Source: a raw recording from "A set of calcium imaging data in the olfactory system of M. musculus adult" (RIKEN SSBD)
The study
In vivo two-photon GCaMP imaging of the adult mouse olfactory system (sensory neuron cell bodies, their axon terminals in glomeruli, mitral/tufted cells), comparing activity during nasal airflow and during odors at several dilutions.

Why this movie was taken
It is one recording of many, not selected for what it shows, so it may be uneventful. A living, tracheotomized mouse gets valeraldehyde 1:100 (inferred from the file label) for 12 s under artificial sniffing, one cycle per 0.6 s (inferred). Stimulus times were not recorded; onset near 55 s is inferred from other trials of the series. GCaMP3 reports calcium in olfactory bulb mitral/tufted cells (dendrites in glomeruli, inferred). Both panels show the same 211 x 32 µm strip, 0.66 µm per pixel, enlarged 3x. Top: fluorescence, fixed contrast, gamma 0.8, lightly smoothed. Bottom: dF/F against the 48-53 s mean, 4 µm blur, detector offset not subtracted; black no change, red +30%, yellow +80%, white +150% or more, blue -25%, cyan -50%. There are 273 frames, 0.103 s apart, each the mean of 3 scans, from 48.0 to 75.9 s of an 81 s recording. Motion and bleaching are not corrected, so movement or drift can also change dF/F.

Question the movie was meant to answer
Does calcium signal in this strip change around the odor period, and if so where, when and in which direction?

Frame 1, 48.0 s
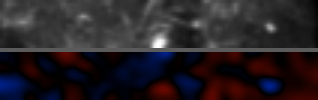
Mitral and tufted cells carry odor information out of the olfactory bulb, and the dim, textured neuropil here is probably their dendrites within glomeruli. Each glomerulus collects axons from sensory neurons that share one odorant receptor. When valeraldehyde binds suitable receptors in the nose, those axons release glutamate, the dendrites depolarize and calcium enters, brightening GCaMP3. Periglomerular and other interneurons can also inhibit these cells, so a fall in calcium would be as meaningful as a rise. Because the mouse breathes through a tracheal opening, artificial sniffing sets nasal airflow, which can itself drive sensory neurons mechanically. The experiment therefore asks what the odor adds to airflow-locked activity.

Now, about 7 s before the inferred odor onset, the cells show no coordinated response. Weak rises and falls lie side by side, with no glomerulus-sized region clearly active. As this frame belongs to the baseline window, values near zero are expected, and the patches probably mix noise, slight tissue movement and ongoing activity. A few compact profiles, the brightest about 10 µm across, stand out from the neuropil. They may be small cell bodies or thick dendrites cut in cross-section; their brightness could reflect dense GCaMP3 or high resting calcium, and one frame cannot separate these.

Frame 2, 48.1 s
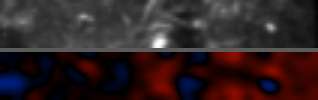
The mitral/tufted cells still show no established response. Over 0.1 s the neuropil around the brightest compact profile moves from slightly below its baseline mean to slightly above it, and the weak rise on the side toward the isolated bright profile strengthens. The opposite end of the strip stays mixed or slightly low. GCaMP3 could begin to report a calcium rise this quickly, so a puff of airflow-driven input is possible, but a single step of this size is no larger than baseline flicker. If sniffing drives it, the same dendrites should brighten again about every 0.6 s, or six frames.

The isolated bright profile stays below its mean in both frames, now with a rise along one side. That pairing suits a small sideways shift or focus change of a bright structure at least as well as a fall in calcium, so it is not evidence of inhibition.

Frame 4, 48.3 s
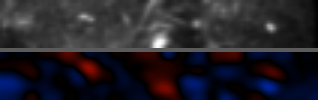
The mitral/tufted cells still show no sustained response, but the weak rise noted at 48.1 s is now fading in a way that could be calcium. The neuropil between the brightest compact profile and the isolated bright one holds about +7% through 48.2 s, then falls to about -1% by 48.3 s. The drop is only about 8 points, and GCaMP3 can dim at this pace: in beating heart cells its fluorescence decays in about 0.22 s (PMC4630588). Calcium clearing from dendrites between two puffs of airflow-driven input therefore remains as possible as noise or a small focus change. Less than one 0.6 s cycle has passed, so repetition must decide.

The isolated profile keeps its fall with a rise alongside, and the curved bright profile across the strip shows a similar pair, with the rise on the same side. Separate structures offset in one direction, by about 1.3 µm, show that the tissue sits displaced from its average baseline position, strengthening the movement reading over local inhibition at these profiles.

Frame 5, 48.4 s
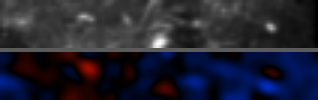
The mitral/tufted cells still give no sustained response. The half of the strip beyond the brightest compact profile, on the isolated profile's side, slips from about +7% at 48.2 s to -6% now, and the neuropil just above the brightest profile falls with it. The dip ends near that profile: the neuropil toward the opposite end does not fall and holds weak, patchy rises. A change that stops at a tissue boundary suits a shared loss of airflow-driven input to one side, or a local focus change, better than noise or a general change in light. The almost unlabelled dim margin dips too, probably because it collects out-of-focus fluorescence from labelled dendrites beside it.

The curved profile keeps its adjacent rise and fall, and the isolated profile keeps its own weaker pair, as expected if the tissue remains displaced. That displacement changes by only about 0.1 µm in this step, so sideways movement does not explain the dip. About 0.4 s has now passed, still short of one inferred sniff cycle, so airflow-locked activity cannot yet be judged.

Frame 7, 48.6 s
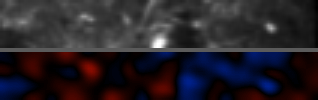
The mitral/tufted cells still show no sustained response, although one inferred sniff cycle has now passed. The neuropil around the brightest profile and toward the isolated one reached its low point at about 48.4-48.5 s and is now climbing: the area above the brightest profile rises from -6% to -2%, the territory toward the isolated profile from -6% to -3%. High at 48.1-48.2 s, low at 48.4-48.5 s and rising at 48.6 s is what one airflow-driven cycle of about 0.6 s would look like, with glutamate released onto these dendrites at each inhalation. One cycle of this size could still be chance, so several more are needed to test for sniff locking.

The nearly unlabelled margin follows the same course, from about -7% to +3%. Its own dendrites are probably too sparse to explain this, so out-of-focus light from the neighbouring neuropil, or a small focus change shared with it, is likelier. The opposite end of the strip takes little part. The paired rises and falls at the curved and isolated profiles persist while the tissue displacement eases from about 1.3 to 0.7 µm.

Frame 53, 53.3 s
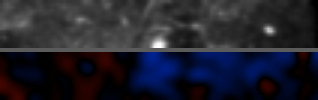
The mitral/tufted cells are not silent before the odor: by the end of the baseline, about 1.7 s before the inferred onset, one side of the strip has been pulsing in step with the inferred sniff. Since 48.1 s the territory toward the isolated profile has risen about every 0.6 s, by roughly 5% either way, and the neuropil above the brightest profile by 8-9%; the curved profile's side pulses by only about 1%. The weak rise at 52.9-53.0 s and the fall by 53.2-53.3 s are the latest of these cycles. Airflow through the nose probably drives mechanically sensitive receptor axons, which release glutamate onto some dendrites but not others; in other work, airflow drove receptor axons in about half of glomeruli (PMC13116878). The pace also suits GCaMP3. Brain pulsation in depth remains possible, but sideways movement at this rhythm is only about 0.05 µm, too small to produce it.

Separately, the tissue has slowly settled into a new position: over 4.7 s the curved, brightest and isolated profiles have all moved the same way, by roughly 1-2 µm. The isolated profile's fall becomes a rise and the curved profile loses its adjacent rise, as expected if displacement produced those pairs.

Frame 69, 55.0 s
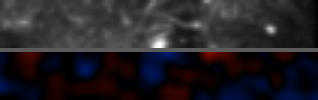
The mitral/tufted cells reach the inferred odor onset with no sustained response, still pulsing weakly with the inferred sniff. The territory toward the isolated profile falls to about -8% at 54.5 s, rises to +6% at 54.8 s and returns to baseline by 54.9-55.0 s; this fits the 0.6 s spacing of the earlier cycles and probably reflects airflow-driven glutamate release. The poorly labelled margin pulses with it, probably through out-of-focus light.

The curved profile's side behaves differently. It takes little part in the airflow rhythm, yet rises by about 5% at 54.5-54.7 s, slightly before the other side, and is back near baseline by 54.9 s. This is about three times its usual fluctuation, but it is brief, so a stronger airflow response, a slight focus change or an early trace of odor cannot be separated.

A thin process beside the dark gap, probably a dendrite beside a vessel, looks sharper, while a small profile toward the curved one has faded and a spot at the strip's edge has emerged. These opposite changes suggest a slight focus shift rather than excitation and inhibition, though local calcium changes cannot be excluded.

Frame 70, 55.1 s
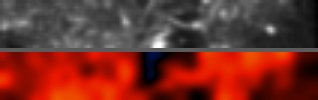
The mitral/tufted cells now probably begin their odor response: calcium rises in one 0.1 s step by roughly 20-45% across neuropil on both sides of the brightest profile, far beyond baseline flicker. The likely cause is valeraldehyde-driven glutamate release from sensory axons depolarizing dendrites in more than one glomerulus; high odor concentrations generally recruit many. The timing matches the inferred onset, but airflow at that moment may contribute.

Unlike the earlier broad rises, this one follows the tissue. Labelled neuropil brightens strongly, while the dark gap and nearly unlabelled margin change little. Stray light would raise dim regions most, and a general gain in brightness would raise the brightest profile, which barely changes. Larger profiles hold their positions, so sideways movement is unlikely, although fine spots sharpening within the neuropil leave room for a focus shift.

The narrow zone above the brightest profile was already low at 55.0 s, so it does not show new inhibition. Persistence over the next frames will test the calcium reading.

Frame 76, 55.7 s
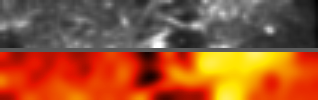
The mitral/tufted cells are now clearly responding, and the rise begun at 55.1 s holds as a calcium response. Neuropil on the curved profile's side reaches about +60-80% by 55.2-55.3 s, then falls to about +30% by 55.6 s. Neuropil between the dark gap and isolated profile climbs further, peaks near or above +120% at about 55.4 s and still holds roughly +80%. The thin process beside the gap brightens too, supporting its identity as a dendrite, while profiles hold position, which argues against sideways movement.

The two territories probably belong to different glomeruli, the stronger perhaps receiving receptor input better matched to valeraldehyde. Faster decay on the weaker side could reflect briefer glutamate release or interneuron inhibition; these data cannot separate them. Its slight upturn at 55.7 s, about one inferred sniff after onset, suggests renewed input but needs repetition.

The poorly labelled margin now rises as well, probably partly through out-of-focus fluorescence. The brightest and isolated profiles change less fractionally, perhaps because their resting fluorescence is high.

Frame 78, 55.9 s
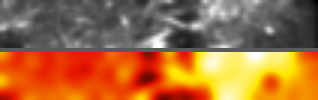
The mitral/tufted dendrites receive a second wave of excitation, strengthening the sniff-locked reading of the 55.7 s upturn. Both territories brighten together at 55.8 s, about one inferred 0.6 s cycle after the 55.1 s rise, probably because the next artificial inhalation brings valeraldehyde and triggers another glutamate release. Two waves still do not prove a rhythm.

The territories then diverge again. The stronger one keeps rising from roughly +80-90% to about +120%, with small patches near +150%, as new calcium entry adds to GCaMP3 signal that had not decayed. The weaker side reaches only about +45-50%, below its first peak, and already slips at 55.9 s. Receptor axon depression or interneuron inhibition could blunt its second response, but neither is visible here.

The process beside the gap climbs to about +80%, in step with the stronger territory, so its dendrite may belong to that glomerulus. Profiles stay in place, arguing against sideways movement.

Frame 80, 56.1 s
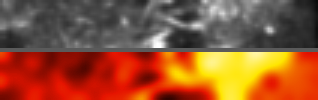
The mitral/tufted dendrites are now between waves of excitation, and the two territories recover at different rates. On the weaker side, calcium signal falls steadily from about +40% to +20-25%, losing nearly half in 0.2 s and ending below the +30% trough after its first wave. The stronger territory slips only from about +120% to +100%, and the process beside the gap stays near +70%, still following that territory.

Glutamate release has probably waned between inhalations. The weaker dendrites' smaller, shorter second wave suits receptor axon depression or interneuron inhibition, whereas larger or longer calcium entry probably sustains the stronger ones. However, both territories and the poorly labelled margin lose a similar 15-20 points, so shared out-of-focus signal or a slight focus change may exaggerate the weaker side's proportional decay.

A patch about 10 µm across in the weaker neuropil drops to roughly +10-15%. It stays above baseline, so it shows lost excitation rather than net suppression. If sniffing paces these waves, calcium should rise again near 56.4 s.

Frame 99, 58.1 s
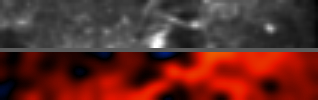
The mitral/tufted dendrites still respond rhythmically, but on a falling background of calcium. The stronger territory rises from about +28% at 57.4 s to roughly +70% by 57.7 s, then returns to +28% by 58.1 s. This single wave lasts about 0.6-0.7 s and begins near 57.5 s, four inferred sniffs after the 55.1 s onset, which strengthens the case that artificial sniffing paces the glutamate release.

Both peak and trough have fallen since the first waves, when this territory exceeded +110% and held near +80% between them. Yet the wave itself spans about 40 points, no smaller than the second wave's roughly 30. Inhalations therefore still evoke calcium entry, while the sustained part fades. Sensory neuron adaptation, less prolonged glutamate release or interneuron inhibition could each cause this; in other work, habituation after 30 s of odor was mostly traced to the sensory neurons themselves (PMC4585128). The weaker territory peaks only at about +20% and falls back to about +10%. The process beside the gap still follows the stronger territory.

Small areas dip slightly below baseline, including the patch noted at 56.1 s. They lie beside or within fine structures, so focus change is as likely as inhibition. The poorly labelled margin rises and falls too, so shared out-of-focus signal probably contributes.

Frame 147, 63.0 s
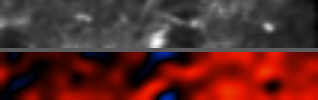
The mitral/tufted dendrites still follow the sniff rhythm, but the sustained calcium beneath each wave has largely gone. The stronger territory peaks near +40% at 62.5-62.6 s, drops to about +10% by 62.9 s and is rising again at 63.0 s, still matching 0.6 s steps from 55.1 s. Its trough has fallen from about +28% since 57.4 s, and its swing from about 40 to 30 points. The pedestal has thus faded more completely than the waves, probably through receptor adaptation or growing interneuron inhibition, while inhalations still drive glutamate release.

The weaker territory pulses only from about +5% to +13%. The process beside the gap still follows its stronger neighbour.

A fine curved profile has sharpened in the weaker neuropil while nearby spots faded, and the tissue has shifted by about 1 µm. Slow drift may therefore distort small areas and explain persistent below-baseline patches, which need not mean inhibition. It cannot explain the waves, which are far faster than the drift. The margin pulses too, so shared out-of-focus signal or pulsation in depth may enlarge the swing.

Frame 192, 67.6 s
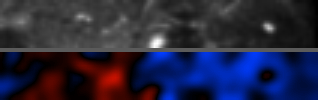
The mitral/tufted dendrites lose their rhythmic odor excitation around the inferred odor offset near 67 s. The stronger territory is only about +7% at 67.0 s, crosses its baseline by 67.1 s and sinks to roughly -16%, locally -22%, by 67.6 s. The wave due shortly after 67.1 s does not appear there, so odor-driven glutamate release has probably stopped. A small wave does appear at 67.2-67.3 s in the margin and above the brightest profile, which suggests that sniffing continues and that the stronger dendrites have lost even the airflow response they showed before odor.

The undershoot could be post-odor inhibition or loss of tonic glutamate input; in other work, suppressed mitral/tufted signals usually came with reduced glutamate (PMC8059884). The process beside the gap fades and an oblique process emerges in the stronger territory, but both would also follow if the surrounding neuropil simply dims and unmasks what lies within it. The same oblique process emerges after odor in three other trials of valeraldehyde, which makes chance drift unlikely, though a displacement triggered by the odor, such as by blood flow, remains possible.

A small rise, locally about +25%, appears around fine profiles in the weaker neuropil. Three other trials show a smaller rise there at nearly the same time, so an offset response is possible as well as refocusing.

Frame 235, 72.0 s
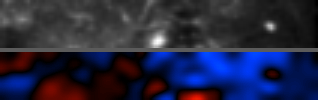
The mitral/tufted dendrites no longer receive rhythmic odor drive and have settled at or below their pre-odor level. Across a full inferred sniff cycle, 71.4-72.0 s, the formerly stronger territory stays near -16 to -21% on average, locally about -26%, and varies by only about 5 points, against swings of 30-40 during odor and 10-15 before it. Sniffing itself has not stopped: the neuropil above the brightest profile still swings by about 15 points with peaks roughly 0.6 s apart. The airflow response has therefore been lost selectively where the odor response was strongest.

This supports receptor adaptation, reduced tonic glutamate input or lasting interneuron inhibition in that territory. The process beside the gap is partly visible and the oblique process in the stronger territory has faded, yet the territory remains low, so focus alone explains the decrease poorly. Uniform bleaching also fits poorly, because the weaker territory stays patchy around baseline, but residual displacement of about 2 µm could contribute.

The weaker territory's local rise has faded with its sharp profiles. A rise below the gap, at the strip's edge, comes and goes between about +3% and +20%, and probably reflects a process or spot moving in and out of view.

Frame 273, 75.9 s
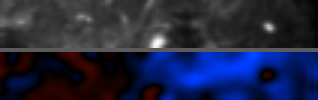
The mitral/tufted dendrites remain without odor-locked excitation at the end of the movie, almost 9 s after the inferred offset, but a trace of the airflow rhythm has returned. The formerly stronger territory stays near -11 to -19% on average, locally about -25%. Within this last inferred sniff it rises by about 8 points to a peak at 75.6-75.7 s and falls again, and the margin does the same; such waves are larger than just after the odor but about half their pre-odor size. Gradual recovery of receptor input from adaptation, or fading inhibition, would produce this. The weaker territory stays patchy around baseline. The process beside the gap fades and the fine curved profile in the weaker neuropil sharpens, yet the low territory hardly changes, so slow drift is at most a contributor.

Overall, calcium rises in both territories from 55.1 s, most strongly between the gap and isolated profile, follows the sniff rhythm over a declining pedestal, and the odor waves end near 67 s. Before odor, the stronger side already pulsed weakly with the sniff; afterward that pulse is reduced and the signal lies below baseline. Three other trials of the same odor show the same decrease, but calcium imaging alone cannot say whether inhibition or reduced input causes it.

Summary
Mitral and tufted cells receive glutamate from sensory axons in glomeruli, and GCaMP3 reports the resulting dendritic calcium. From 48.0 to 55.0 s, the side from the brightest profile to the isolated one already pulsed about every 0.6 s, by 5-9% either way, probably from airflow alone; the curved profile's side barely did. At 55.1 s, calcium rose on both sides. The territory between the dark gap and isolated profile reached about +110-120% near 55.4 s, while the weaker side reached about +60-80%. Waves then recurred every 0.60 s, in phase with the earlier pulses, as artificial inhalations probably delivered valeraldehyde. In the stronger territory the pedestal had largely faded by 63.0 s (trough about +10%), while each wave still swung by roughly 30 points. Odor waves ended around 67.0-67.6 s. The formerly stronger territory then stayed near -16 to -20% on average, and its airflow pulse almost vanished before recovering to about half size by 75.9 s. The weaker side hovered around baseline.

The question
The movie answers this clearly for the rise and better than first appears for the fall. Calcium signal increases at 55.1 s in both territories, most strongly between the dark gap and isolated profile. It pulses through the odor period (55.8, 57.7 and 62.5 s) and ends near 67 s. The abrupt start, match to labelled tissue and regular waves make movement alone unlikely. The stronger territory lies below baseline afterward (67.6, 72.0 and 75.9 s). Three other trials of the same odor repeat the rise (55.2-55.3 s), the decrease (about -17%) and the process it unmasks, so random drift does not explain it. Movement in depth or blood flow triggered by the odor, and the choice between inhibition and reduced input, remain open. Stimulus times were not recorded, and without an odor-free trial, odor specificity is not established.

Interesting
1. Part of the tissue follows the sniff before any odor, in the same phase as during odor (within about 15° in all four trials). Airflow-driven receptor input fits, because the pulse is strong on one side, nearly absent on the other, and sideways movement at that rhythm is mostly below 0.1 µm. In other work, artificial or continuous airflow drove receptor axons in about half of glomeruli (PMC13116878). High confidence in the rhythm, moderate in its neural origin, since pulsation in depth is not measured. Test by stopping or changing the airflow without odor.

2. After odor, the stronger territory loses both its resting signal and its airflow pulse, while the neuropil above the brightest profile keeps about half of its pulse. A shared cause would be adapted sensory neurons that no longer supply tonic or airflow-driven glutamate; in other work, suppressed mitral/tufted signals usually accompanied reduced glutamate (PMC8059884). Moderate confidence that the decrease is neural, low in its cause. Test with a calcium-insensitive second label, glutamate imaging on the same dendrites and local blockade of GABA receptors.

3. The kymograph suggests a pedestal beside the brightest profile that lasts until about 67 s, but the tissue shifted by about 2 µm and carried bright structures into the sampled line. With that shift removed, most of the pedestal there fades by 63 s too, so a true difference between neighbouring dendrites is unproven. Test with motion-corrected volumes.

